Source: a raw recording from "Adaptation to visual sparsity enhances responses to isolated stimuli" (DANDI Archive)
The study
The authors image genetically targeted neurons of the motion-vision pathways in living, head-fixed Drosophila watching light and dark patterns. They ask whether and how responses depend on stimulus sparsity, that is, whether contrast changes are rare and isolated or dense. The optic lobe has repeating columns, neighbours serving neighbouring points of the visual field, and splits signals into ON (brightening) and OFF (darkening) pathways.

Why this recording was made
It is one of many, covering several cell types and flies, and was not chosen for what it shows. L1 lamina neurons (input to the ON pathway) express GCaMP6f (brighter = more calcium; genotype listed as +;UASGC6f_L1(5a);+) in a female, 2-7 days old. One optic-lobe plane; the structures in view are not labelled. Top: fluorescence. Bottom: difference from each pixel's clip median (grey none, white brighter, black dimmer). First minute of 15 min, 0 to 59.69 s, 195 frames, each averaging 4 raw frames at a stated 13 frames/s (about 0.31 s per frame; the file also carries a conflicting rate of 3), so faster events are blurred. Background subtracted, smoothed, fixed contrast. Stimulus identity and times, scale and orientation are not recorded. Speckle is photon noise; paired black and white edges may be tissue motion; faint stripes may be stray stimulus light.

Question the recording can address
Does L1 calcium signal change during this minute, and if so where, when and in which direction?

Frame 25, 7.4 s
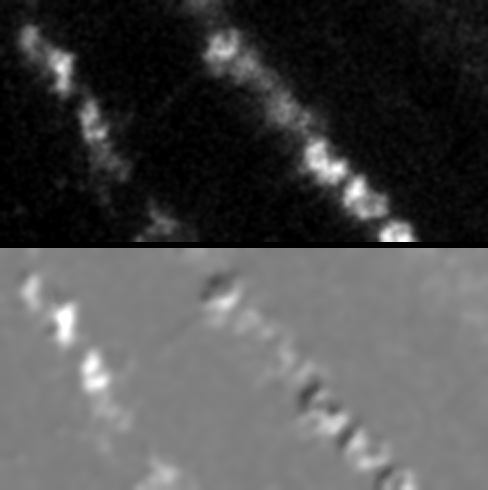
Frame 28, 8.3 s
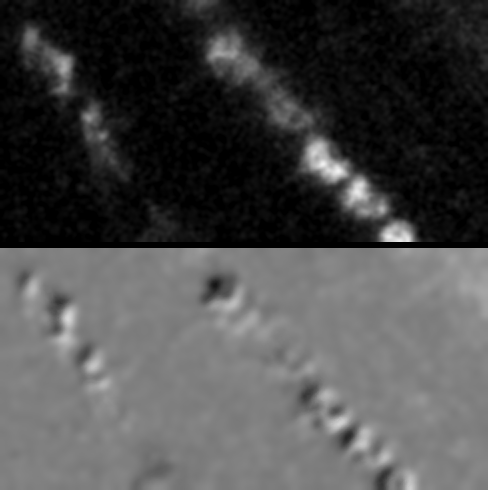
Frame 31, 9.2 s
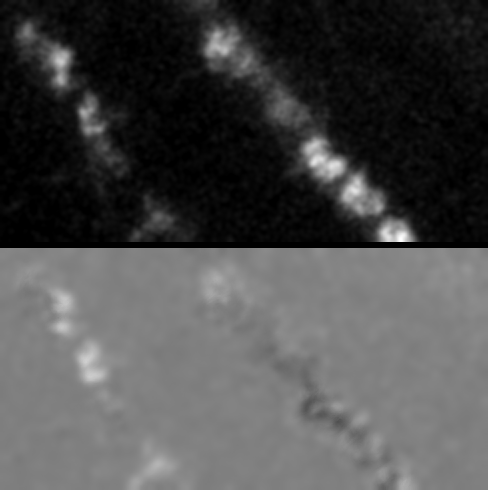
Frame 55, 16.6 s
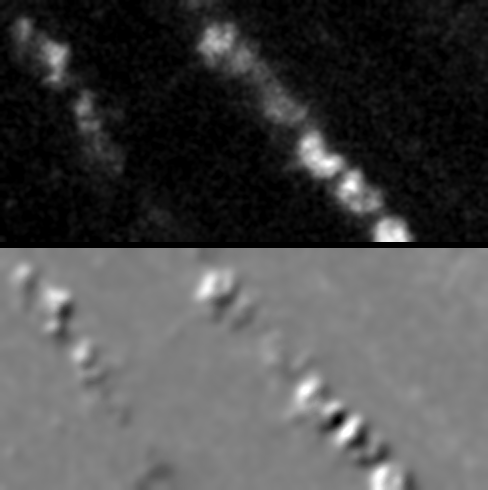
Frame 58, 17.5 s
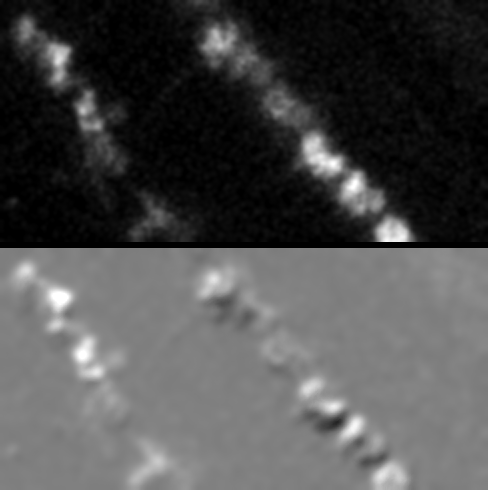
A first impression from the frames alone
Two arbors that may belong to one L1 cell show very different calcium swings. A faint process runs from the upper end of the brighter row to the middle of the dimmer row. The brighter terminal at its end is the only one in its row that hints at following the flashes, by about 5%, while one middle dimmer terminal swings by about 45%. If the process is an L1 axon, visual space is shared and cannot explain the difference, which would point to compartmentalized calcium between the M1 and M5 arbors (inference). A higher resting signal or out-of-focus fluorescence would also shrink the fractional change.

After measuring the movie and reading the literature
Inner L1 terminals respond more than outer ones
In three flies the inner row of L1 nerve endings brightened more with brief events than most of the outer row, and thin fibres appear to join the rows, but no single cell was traced from end to end and the first reader's example paired the wrong endings.

The test this idea needs, following one L1 cell from its M1 arbor to its M5 arbor, cannot be run: labelling is dense, there is one plane, and layers are unmarked.

L1 axons branch at two depths, M1 and M5 (established). The movie shows a brighter outer and a dimmer inner row of terminals. The reader joined one of each by a faint process and contrasted swings of about 5% and 45%.

The process exists but vanishes short of the inner row, aimed at the lower middle inner terminal. The 45% swing belongs to the upper middle one, so the quoted contrast probably mixes columns. For the likelier pair, in frames 15-72, fractional swings are 8% and 30% while absolute changes agree: 79 and 105 raw units, ratio 1.1 [0.7, 2.1]. That meets one of the reader's refuters, and a brighter outer baseline would suffice there.

At four later events the inner partner rose more in 4 of 4 (mean 107 against 4 raw units). Averaged over three frames this falls to 34 against 2, only z 2.1.

Across flies the row difference holds at isolated events: the inner terminal is larger in absolute terms in 30 of 30, 20 of 20 and 14 of 15 comparisons, in three of three flies. Comparisons within a fly are not independent, and events were chosen on inner traces. In rec_16123910 rows are of similar brightness; an outer terminal changes by 31 raw units and the inner one its process approaches by 262. Against a general rule, three of five outer terminals in rec_16123873 respond clearly, and in frames 15-72 two of them match or exceed one inner terminal in raw units.

Could the processing have made this? Averaging four raw frames blurs events in both rows alike. White clipping is under 3.2% in every terminal. Median display, alignment and the one-minute excerpt do not favour one row, though adaptation beyond this minute is unseen. Dim processes sit near the black clip, so their own signal is unreadable.

Seen: larger event responses in the inner row. Untested: one-cell origin, layer identity, other labelled cells, different visual positions, indicator ceiling. The nearest paper opened, PMC5342825, describes compartmentalized Tm3 calcium; C2 and C3 show the opposite depth gradient. L1 was imaged in M1. What may be new is only the L1 case, and Yang et al. 2016, unopened, may hold it. The archive abstract does not mention layers, and the paper's text was not found.

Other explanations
1. Wrong partner (D4, not D3). For: trajectory. Against: last 30 pixels unseen. About 75%; it removes the quoted 8% versus 45%.
2. Unresponsive pedestal in the outer row (other labelled cells, out-of-focus light, high resting fluorescence). For: B1 is about 3 times brighter than D4 with equal absolute change in frames 15-72. Against as sole cause: absolute differences in rec_16123910 and at late main-movie events. Contributes in the main movie about 60%; sole cause about 20%.
3. Different columns, or several columns in one blob, so visual space is not shared. For: outer terminals in rec_16123873 differ from z 0.4 to 11.8 along one row, as location-dependent responses would; B1's response fills only part of its blob. Against: all five outer terminals in rec_16123910 are weak while all four inner ones respond. About 35%.
4. Motion or focus. B1 runs opposite to the outer row's slow drift (r about -0.5). Against: similar before and after shift regression in the other two movies. Under 10% for inner responses; in the main movie regression changes some values markedly, and B1's late null has sd about 24 raw.
5. Stray stimulus light. In rec_16123910 gap background moves by -5 to +4 raw at events, but the far upper-right area moves by up to 52 in 4 of 6 events, so light or other tissue does change there. Under 5% for 262-327 raw in inner terminals.
6. Indicator near its ceiling in a high-calcium outer arbor: not testable; about 20%.

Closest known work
Nearest opened: PMC5342825 (FlpStop, passages). Citing Yang et al. 2016 it says Tm3 calcium, unlike voltage, varies non-uniformly across arbors and is compartmentalized, with M5 calcium much smaller than voltage predicts. Same: arbor-specific calcium in a fly visual neuron. Differs: Tm3, and M5 is the small one.
PMC13211874 (passages): C2 and C3 responses weaker in proximal medulla layers. Differs: other cells, opposite gradient.
PMC8967382 (passages): L1 GCaMP6f in M1 terminals, negative to brightening. No M1/M5 comparison in the passages read.
PMC7485980 (passages): L1 and L2 calcium under serotonin; no L1 layer comparison in the passages read.
Yang et al. 2016: not opened (PMC5606228, an id from memory, was not in the collection); the likeliest place for an L1 M1/M5 comparison.
Left as possibly new: only that the case is L1, with the deeper row the larger.

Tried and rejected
First process region overlapped D3 and gave a false r of 0.88; replaced by a ridge-following core-minus-flank measure with no usable signal. First pulse measure used mixed peak frames. The a check measure for the other two movies took a maximum over three frames, which favours noisy traces; replaced by fixed-frame measures with counts. A check stopped on an indexing error and was rerun as 39. Late-epoch regression on D5 gave B1 0%, D4 0%, D3 19% and was uninformative because D5 drifts there. First script failed on an import. Searches for an L1 layer comparison found none.

